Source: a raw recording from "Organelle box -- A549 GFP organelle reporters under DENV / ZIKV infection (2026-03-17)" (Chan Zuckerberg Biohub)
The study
Live A549 human lung adenocarcinoma cells, each well carrying one GFP-tagged organelle marker, were filmed with Dengue virus, with Zika virus or uninfected (two replicate wells), to build a collection of organelle and label-free images. With this marker there are 9 Dengue, 9 Zika and 17 uninfected fields.

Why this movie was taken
It is one field of the Dengue well, C5; nobody chose it for what it shows, and it may be uneventful. Left: GFP-tagged G3BP1, a marker for stress granules, as a maximum projection that may not span the whole cell depth (gamma 0.7; brightest parts can saturate). Right: label-free phase, one plane. Spinning-disk confocal, 0.353 µm per pixel. Five frames, at 0, 6, 12, 18 and 24 h after the first; filming began a few hours after virus was added, dose not given. No channel reports which cells are infected. Cells can move, divide or detach unseen between frames. Bleaching, drift and focus are uncorrected. Fields of one well may overlap and are not independent replicates.

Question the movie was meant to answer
Do the distribution and brightness of G3BP1, and the shape and number of the cells, change over 24 h in the Dengue well, and does this differ from the uninfected and Zika wells?

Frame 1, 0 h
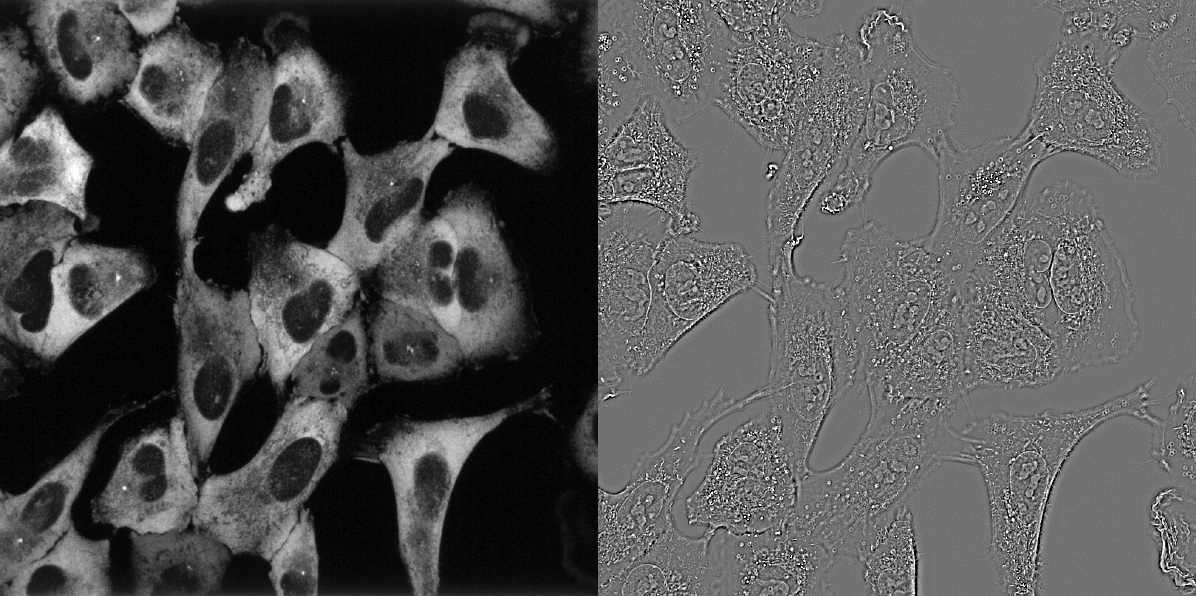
These A549 lung epithelial cells carry GFP-tagged G3BP1, an RNA-binding protein that is normally dispersed through the cytosol. When stress kinases phosphorylate eIF2α, translation initiation stalls, ribosomes run off, and the exposed mRNA binds G3BP1, driving condensation into many cytoplasmic stress granules. Dengue virus tests this system because its positive-strand RNA genome is translated and copied at ER membranes, producing double-stranded RNA that can activate the kinase PKR. In other work, however, flaviviruses often suppress granule assembly, and dengue-2 noncoding RNA binds G3BP1, so infection need not produce granules.

A few hours after virus addition, most cells show no widespread stress-granule response: G3BP1 fills the cytoplasm fairly evenly and is largely excluded from the nuclei. Several cells contain one or a few compact bright puncta, including one beside the nucleus of a wedge-shaped cell. These could be small granules or aggregates of the tagged protein; one frame cannot separate them. Brightness differs between neighbours, probably reflecting unequal reporter expression as well as cell thickness. The cells are mostly spread and attached, with visible nucleoli and open ground between them, and one extends a knobbly, G3BP1-rich process. Nothing here identifies infected cells, and early infection could look just like this.

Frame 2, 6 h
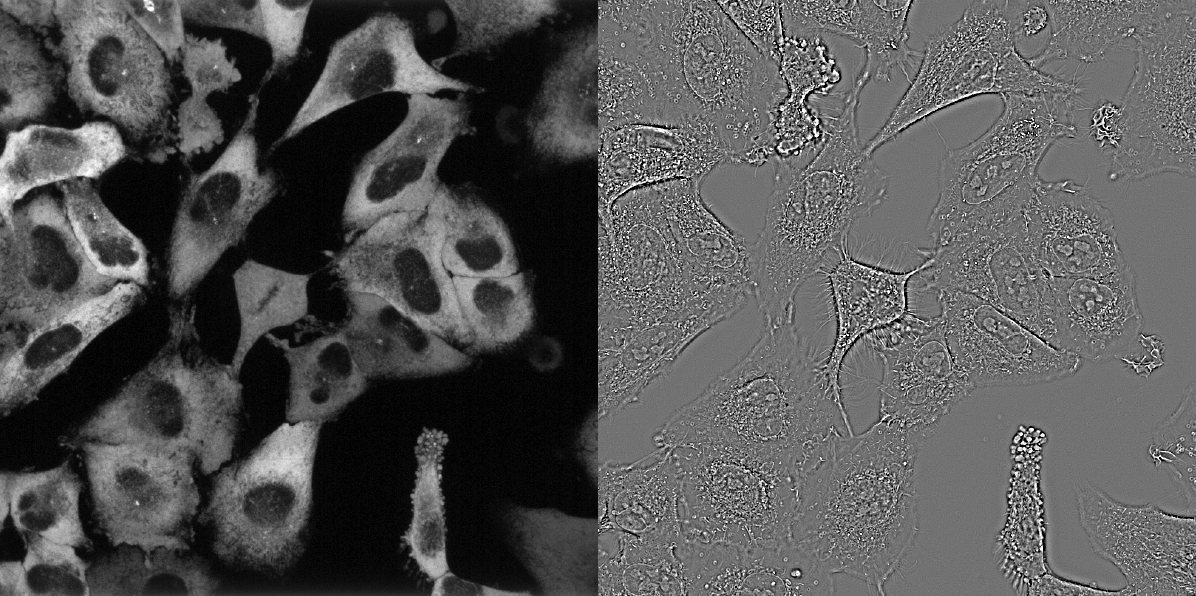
The cells are still moving and cycling rather than mounting a broad stress response. One central cell is in mitosis, apparently at metaphase: its nuclear envelope has broken down, so G3BP1 spreads through the former nuclear space and is excluded only from a narrow bar, the chromosome plate seen edge-on. Fine fibres around this angular cell are probably retraction fibres that keep it anchored as it pulls in. A second cell is probably finishing division: it is pinched into two lobes joined by a waist, each with a small, faint region of lower G3BP1 where a daughter nucleus could be re-forming. Its blebs lie mainly on the outer parts of the lobes, as often seen during cytokinesis.

The neighbours have changed shape and position so much over six hours that few can be matched with confidence. Their G3BP1 remains diffuse and cytoplasmic, with a few small puncta beside some nuclei and no burst of scattered granules. Brief granules could have come and gone between frames.

One narrow, undivided cell is also covered in blebs, where cortical contraction is probably pushing out weakly attached membrane. This could reflect retraction, motility or early death. The knobbly process seen at 0 h shows that such surfaces were already present, so they cannot be attributed to Dengue.

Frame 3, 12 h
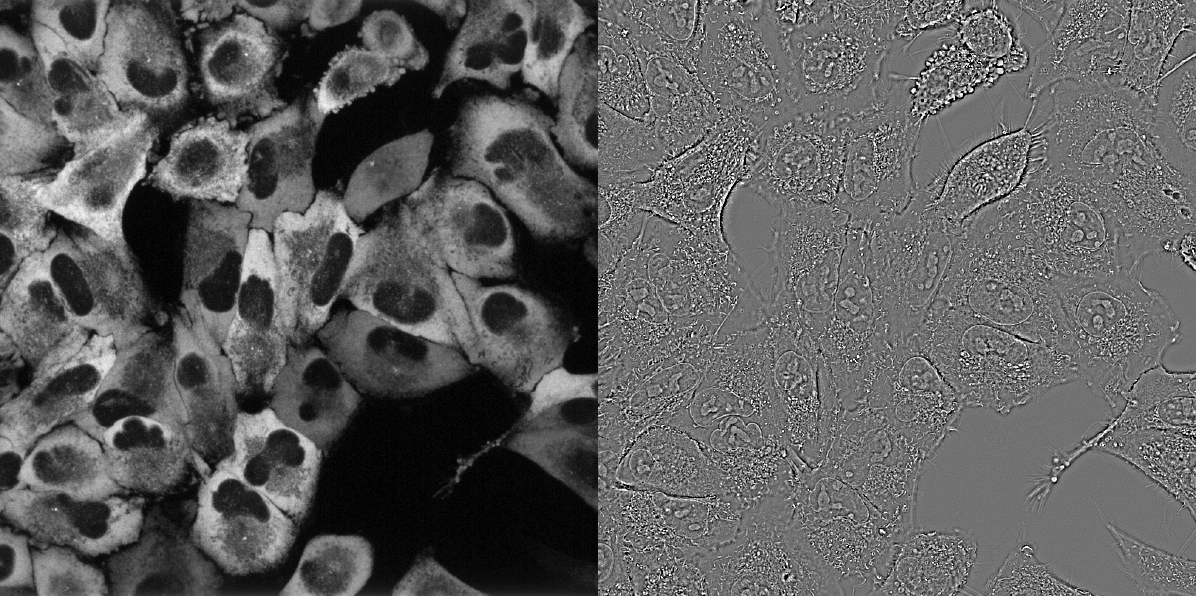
The cells have packed together into a more continuous sheet, with noticeably more nuclei in view; they now cover about four-fifths of the ground, up from about three-fifths at 6 h. A549 cells typically divide about once a day, so six hours of division alone probably cannot explain this; cells likely also crawled in. Cycling continues: a spindle-shaped cell at the edge of the upper gap has probably entered mitosis, because G3BP1 now fills most of its nuclear space, phase shows condensed rods there, and retraction fibres tether its tips. The metaphase cell seen at 6 h is no longer recognisable, so its division cannot be confirmed. A cell with one large and one small nuclear body stays near its old position, arguing against a large stage shift.

G3BP1 remains cytosolic, with only a few small puncta and no broad granule assembly. Many cells have a dimmer, grainy zone beside the nucleus, which is sometimes indented or lobed toward it. Crowded organelles there probably displace cytosol. Dengue-remodelled ER is one candidate, since flaviviruses can gather ER beside the nucleus (PMC10754076), but ordinary Golgi and ER, crowding or a different focal plane could do the same. Lobed nuclei were already present at 0 h, and uninfected wells also contain milder zones and lobed nuclei, so neither identifies infection. Blebbing persists in only a few cells, so there is no widespread death.

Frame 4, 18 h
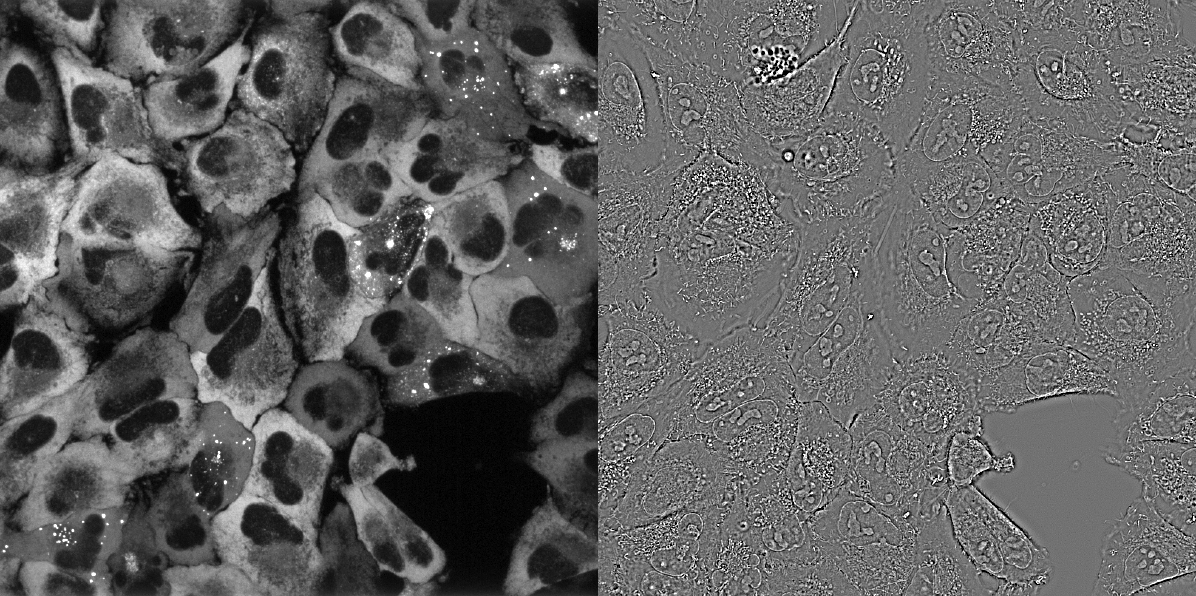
A subset of cells has switched to condensing G3BP1: about seven now hold many bright cytoplasmic granules, typically about 1 µm wide, while their immediate neighbours keep it diffuse. Cytosol between the granules is often dimmer than in the brighter neighbours, but depletion probably explains little of this. In three such cells the granules hold only about a tenth of the tagged G3BP1 signal, a minimum because the brightest saturate. Low reporter expression or thin cytoplasm is therefore likely too, and some granule-free cells are just as dim. A medium-wide stress should hit most cells, so this patchwork suggests a trigger inside individual cells. Viral double-stranded RNA crossing a threshold is a good candidate, acting through PKR to form stress granules or through RNase L, which in A549 cells yields smaller G3BP1 bodies (PMC7008361). Without an infection marker, neither is shown; diffuse cells may be uninfected, earlier in infection or suppressing granules.

Rounded, grainy zones beside many nuclei now press them into crescents and lobes. They also occur in granule-free cells, so the two changes need not go together. The sheet has closed the central gap, and most granule-bearing cells remain spread and attached, so condensation is not yet accompanied by obvious death.

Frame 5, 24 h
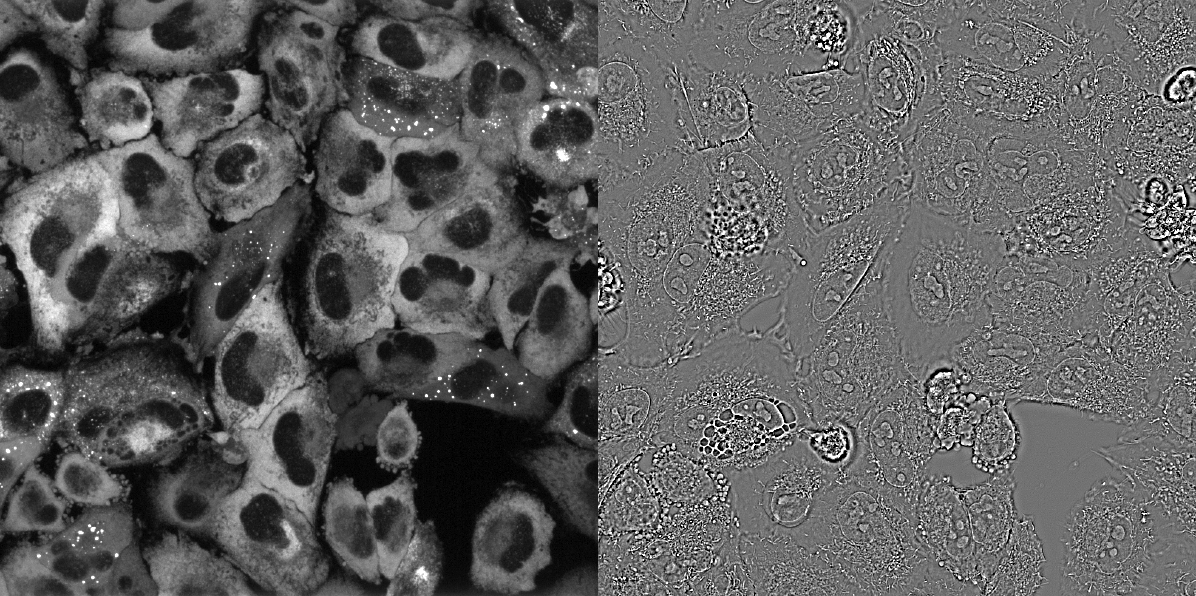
Cell injury is now appearing alongside the patchy G3BP1 condensation. The elongated cell in the centre, diffuse at 18 h, has formed scattered granules while its neighbours stay diffuse, which again points to a trigger inside individual cells. Its cytosol was nearly as dim before, so the dimness preceded condensation. About ten cells now have granules, modestly more than at 18 h, but the responders have turned over. The cell beside the lower gap and one near the lower edge still hold puncta, though these could have dissolved and re-formed between frames. At least three 18 h responders can no longer be found. A retracted, fragmenting cell with puncta lies where one of them was, and a refractile, rounded body lies near another's old place. Some responders may therefore have died, though matching across six hours is uncertain.

More cells are rounded, blebbing or refractile, and small gaps have reopened, although cells still cover about nine-tenths of the ground. One granule-bearing cell has a ring of round vacuoles, clear in phase and excluding G3BP1, around a bright perinuclear mass. Swollen ER or endolysosomes are possible; viral remodelling is a guess. Bright patches beside a few other nuclei could be G3BP1 accumulation or thicker cytoplasm. Many rounded cells lack obvious granules, so visible condensation is not needed for injury. Attributing either change to Dengue rests on comparison with the other wells, since nothing here marks infection.

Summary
G3BP1 is normally a diffuse cytosolic RNA-binding protein. When translation stalls or RNA is cut during antiviral sensing, it can condense with RNA into granules. At 0 and 6 h these A549 cells kept it diffuse, with only a few small puncta, while they moved and divided: at 6 h one was in metaphase and another probably in cytokinesis. By 12 h the cells had packed into a denser sheet, another had probably entered mitosis, and many had a dim, grainy zone beside the nucleus; these zones were more rounded by 18 h. At 18 h about seven cells held many cytoplasmic granules while their neighbours stayed diffuse. At 24 h about ten did, including a central cell that had been diffuse at 18 h, while at least two apparently kept theirs and at least three 18 h responders were lost from view. This patchwork fits a trigger within individual cells, such as viral RNA sensing, but infection was not measured. By 24 h more cells were rounded, blebbing or vacuolated, and small gaps had reopened.

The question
G3BP1 distribution changes clearly in a minority of cells, from diffuse at 0–12 h to granular at 18 and 24 h. Brightness is inconclusive: neighbours already differ at 0 h, the central cell was dim before its granules formed, and bleaching, focus and saturation are uncorrected. Cells cover more ground over time, about 58% at 0 h and 90% at 18 and 24 h, probably through division, migration and spreading, so no net loss is seen. More cells are rounded, blebbing or refractile at 24 h; lobed nuclei were present from 0 h.

Compared with five other fields, granules distinguish the virus wells. A second Dengue field also gained granular cells at 18 and 24 h. One Zika field had some by 12 h and many at 18 h, and its cover stalled near 57%. In three uninfected fields, one cell had a cluster of granules at 12 h and G3BP1 otherwise stayed essentially diffuse; isolated puncta were common. All three uninfected fields also filled in, so growing cover is not a Dengue effect. Few fields, one well per virus and overlapping positions make this suggestive, not a tested difference.

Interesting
1. The granules are mostly round, scattered and about 1 µm wide. They could be PKR-driven stress granules or RNase L-dependent bodies, which in other work are small and spherical and form even with cycloheximide (PMC11234502). I am confident of condensation but not of type. Test them with cycloheximide, expected to dissolve classical stress granules but spare RNase L bodies, and with PKR or RNase L knockouts plus viral RNA staining.

2. Rounded perinuclear zones with less G3BP1 press nuclei into crescents and lobes, with or without granules. They could be virus-remodelled ER, which flaviviruses gather beside the nucleus (PMC10754076), or ordinary crowded organelles. Lobed nuclei and milder zones also occur in uninfected wells, so a link to infection is a guess. Stain for NS3, double-stranded RNA, ER and Golgi.

3. At 24 h one granule-bearing cell has large clear vacuoles around a bright perinuclear G3BP1 mass. Similarly vacuolated cells appear in the second Dengue field and the Zika field, and I saw none in three uninfected fields. This could be ER or endolysosomal swelling with protein accumulation, or dying cells. They are few, so confidence is low to moderate. Film every few minutes with ER, lysosome and death markers, then stain for viral antigen.

